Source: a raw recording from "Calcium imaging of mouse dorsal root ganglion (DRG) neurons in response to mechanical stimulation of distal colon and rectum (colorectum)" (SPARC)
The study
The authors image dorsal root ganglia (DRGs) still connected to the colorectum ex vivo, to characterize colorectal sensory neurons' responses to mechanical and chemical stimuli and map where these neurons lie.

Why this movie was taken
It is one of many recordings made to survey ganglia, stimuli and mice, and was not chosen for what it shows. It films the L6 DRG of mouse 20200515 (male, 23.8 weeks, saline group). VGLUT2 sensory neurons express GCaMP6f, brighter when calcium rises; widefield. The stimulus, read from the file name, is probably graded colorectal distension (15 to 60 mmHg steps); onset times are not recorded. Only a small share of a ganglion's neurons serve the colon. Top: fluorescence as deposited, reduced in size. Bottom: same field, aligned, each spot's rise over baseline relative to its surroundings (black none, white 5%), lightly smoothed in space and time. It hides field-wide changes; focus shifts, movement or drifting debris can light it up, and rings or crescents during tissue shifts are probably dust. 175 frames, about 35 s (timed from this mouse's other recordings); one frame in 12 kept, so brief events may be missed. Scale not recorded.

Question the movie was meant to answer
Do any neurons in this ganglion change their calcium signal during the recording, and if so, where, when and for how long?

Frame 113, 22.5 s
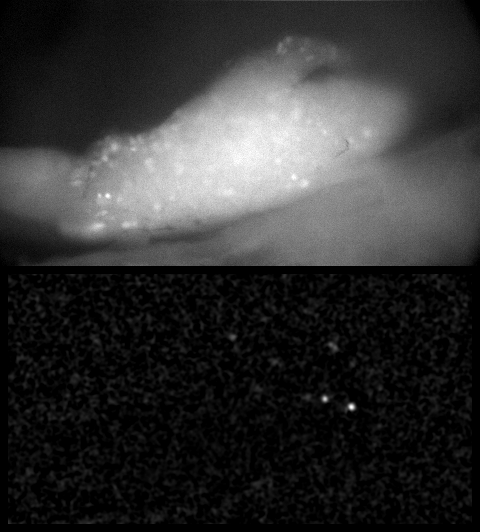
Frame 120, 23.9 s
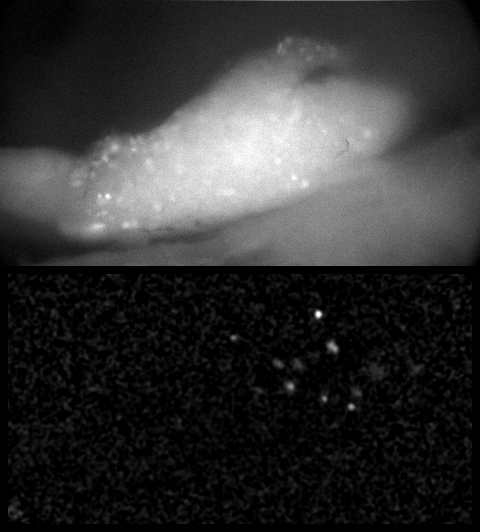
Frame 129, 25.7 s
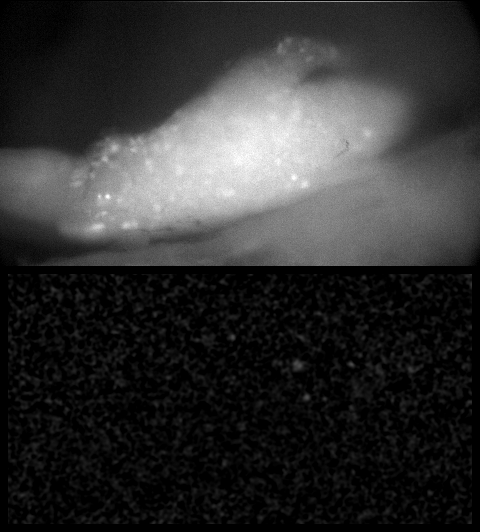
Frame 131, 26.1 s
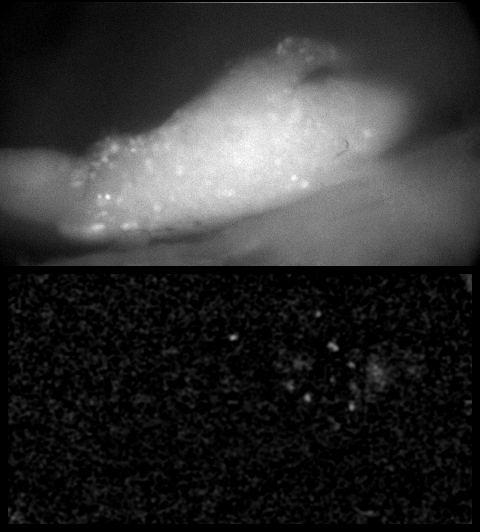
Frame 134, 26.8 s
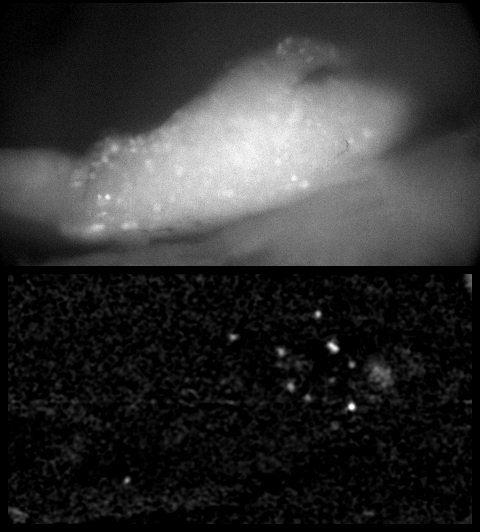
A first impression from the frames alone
The same neuron is first to fire in the third round, late to fire in the fourth, and only then keeps firing after release. Seen: this soma is on by about 19.7 s, before the ganglion shifts (about 20.3 s). It fades from about 23.3 s and is nearly lost by 24.9 s, about 1 s after the ganglion springs back. In the fourth round it is absent at 26.1-27.0 s although many cells are already active. It appears by 28.0 s, becomes one of the strongest signals, and stays up to the end, more than 4 s after the spring-back at 30.6 s. Simple threshold recruitment predicts that an early cell stays early under a stronger stimulus. Inference: its excitability changed between the rounds, for example through a refractory period or afterhyperpolarisation after about 4 s of firing, followed by a lasting depolarisation or after-discharge. Alternatively, the 19-24 s and 27-35 s episodes are spontaneous and only overlap the rounds by chance.

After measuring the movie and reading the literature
A neuron whose firing seldom follows the stretches
One small nerve cell lit up during two of the gut stretches in this recording, but it ignored them in the next one and was probably active before them in another, so chance overlap with its own slow firing bouts is likelier than a change in its sensitivity, though not proven.

The first reader saw one small soma light early in the third distension round, late in the fourth, and stay lit after release. They suggested its excitability had changed, and listed chance overlap of spontaneous bouts as the alternative.

The main limits come first. No pressure log exists, intervals between recordings are unknown, and the cause of the firing cannot be tested here. One of my own arguments also failed. The soma rises about 0.8-1 s before the tissue moves in round 3, but a second cell, which follows the tissue shift in rounds 1 and 2, rises with it. The step may have begun before visible movement, so the early start neither shows that the cell was first nor that it was undriven.

The events themselves are real. Measured in the fluorescence panel, the soma is flat for 90 frames (SD 0.47%), reaches +6% in round 3, rises again from frame 137 to +12%, and ends at +11.4%. Both episodes have the same centre and width. Between them it stays at +1.2% (SEM 0.17%), which the processed panel hides. In round 4 it is one of 4 late cells among 14, and 7 of 22 active spots are high at the end.

The excitability reading needs a distension afferent. This soma answers 2 of 4 rounds here. In the next distension recording, at the same focus, it answers none, while neighbouring cells respond strongly. In another distension recording, a spot of nearly the same position and size is bright at the first frame, peaks before the first response of a locked cell, and has no positive match to the locked cells (r = -0.39). In the main movie its correlation with them (0.52) does not clearly beat time-shifted copies (p = 0.10), while two neighbours do. A third distension movie is too softly focused to count.

Against my reading, both bouts here begin near a round, one small rise elsewhere coincides with other cells, and only 2 of 22 spots were active before the first displacement.

I infer slow bouts not reliably tied to the steps, at about 60%. A real change in excitability or fatigue stands at about 20%. The claim covers this one soma only.

In the text read, the source paper sorts neurons by the pressures they answer and does not report this; its figures were unavailable. The nearest work opened found spontaneous activity in about 8% of control ganglion neurons in living mice. What remains is modest: one run may be too little to call such a cell a distension afferent.

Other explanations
1. An unreliable distension afferent whose excitability changed or fatigued (the reader's main inference): about 20%. For: 2 of 2 main-movie bouts start near rounds, T starts with G, larger second response. Against: no response in L1_3, active before the first step in L2_2, calcium not recovered before round 4. A long inactivation lasting through L1_3 would rescue it.

2. Slow after-discharge or delayed recruitment by the strongest step, shared with E and F (round 4 only): about 12%. For: all three start at 27-29.5 s and are high at the end. Against: E and T do not respond in L1_3, F only decays there, and E has one long bout in L0_2.

3. Drive from another tissue disturbed by distension, or from contractions: about 7%. Not testable here.

4. Motion, focus or dust artefact: about 1%. Compact stationary soma, smooth trace through tissue jumps, and not seen in L1_3, where displacement was at least as large.

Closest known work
Nearest: PMC11017743 (opened in part), in vivo GCaMP6s imaging of L4 DRG. Spontaneous activity in 7.9% of neurons in saline controls, 23.9% in arthritis. Same: DRG somata active without an applied stimulus. Differs: in vivo, lidocaine-checked, no gut stimulus. What is left as new: only that one soma in an ex vivo colorectal preparation can look like a step responder in one run and not in the next.

PMC6513768 (opened in part): same laboratory and step protocol; GCaMP6f usually back to baseline within 1-2 s, so a plateau over 4 s after release is more than indicator decay (inference). No spontaneous bouts found in the passages read.

PMC7991386 (opened): same preparation and protocol, as above.

PMC13254814 (opened in part): bladder afferents, rare constitutively firing fibres inhibited by noxious stimuli. T's rise in round 4 does not fit that class.

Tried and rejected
Two adjacent somata (centroids agree to 0.03 px). Motion or focus artefact (sub-pixel tracking, stable plateau). T hidden in L1_3 by focus (A, B, C and D visible, equal sharpness) or by a calcium ceiling (ratio at rest, 1.023-1.027).

My own first argument, 'T starts before the tissue moves, so it is not driven by the step', is rejected: G does the same in round 3.

Phase-correlation shift is peak-locked in places, so gradient-based displacement was used for rounds 1-3; it is irregular in round 4 (frames 128-137), where locked cells set the start. The T2 fit in L2_2 did not converge on the cell and was not used.

Processing: the bottom panel's baseline, temporal smoothing and 5% display limit hide the 1.2% residue and cap the plateau. They did not create the events, which are in the fluorescence panel. Keeping 1 frame in 12 limits timing to about 0.2 s and could hide brief events. The raw full-rate file was not available.

Literature searches on after-discharge and visceral spontaneous activity gave no closer match.

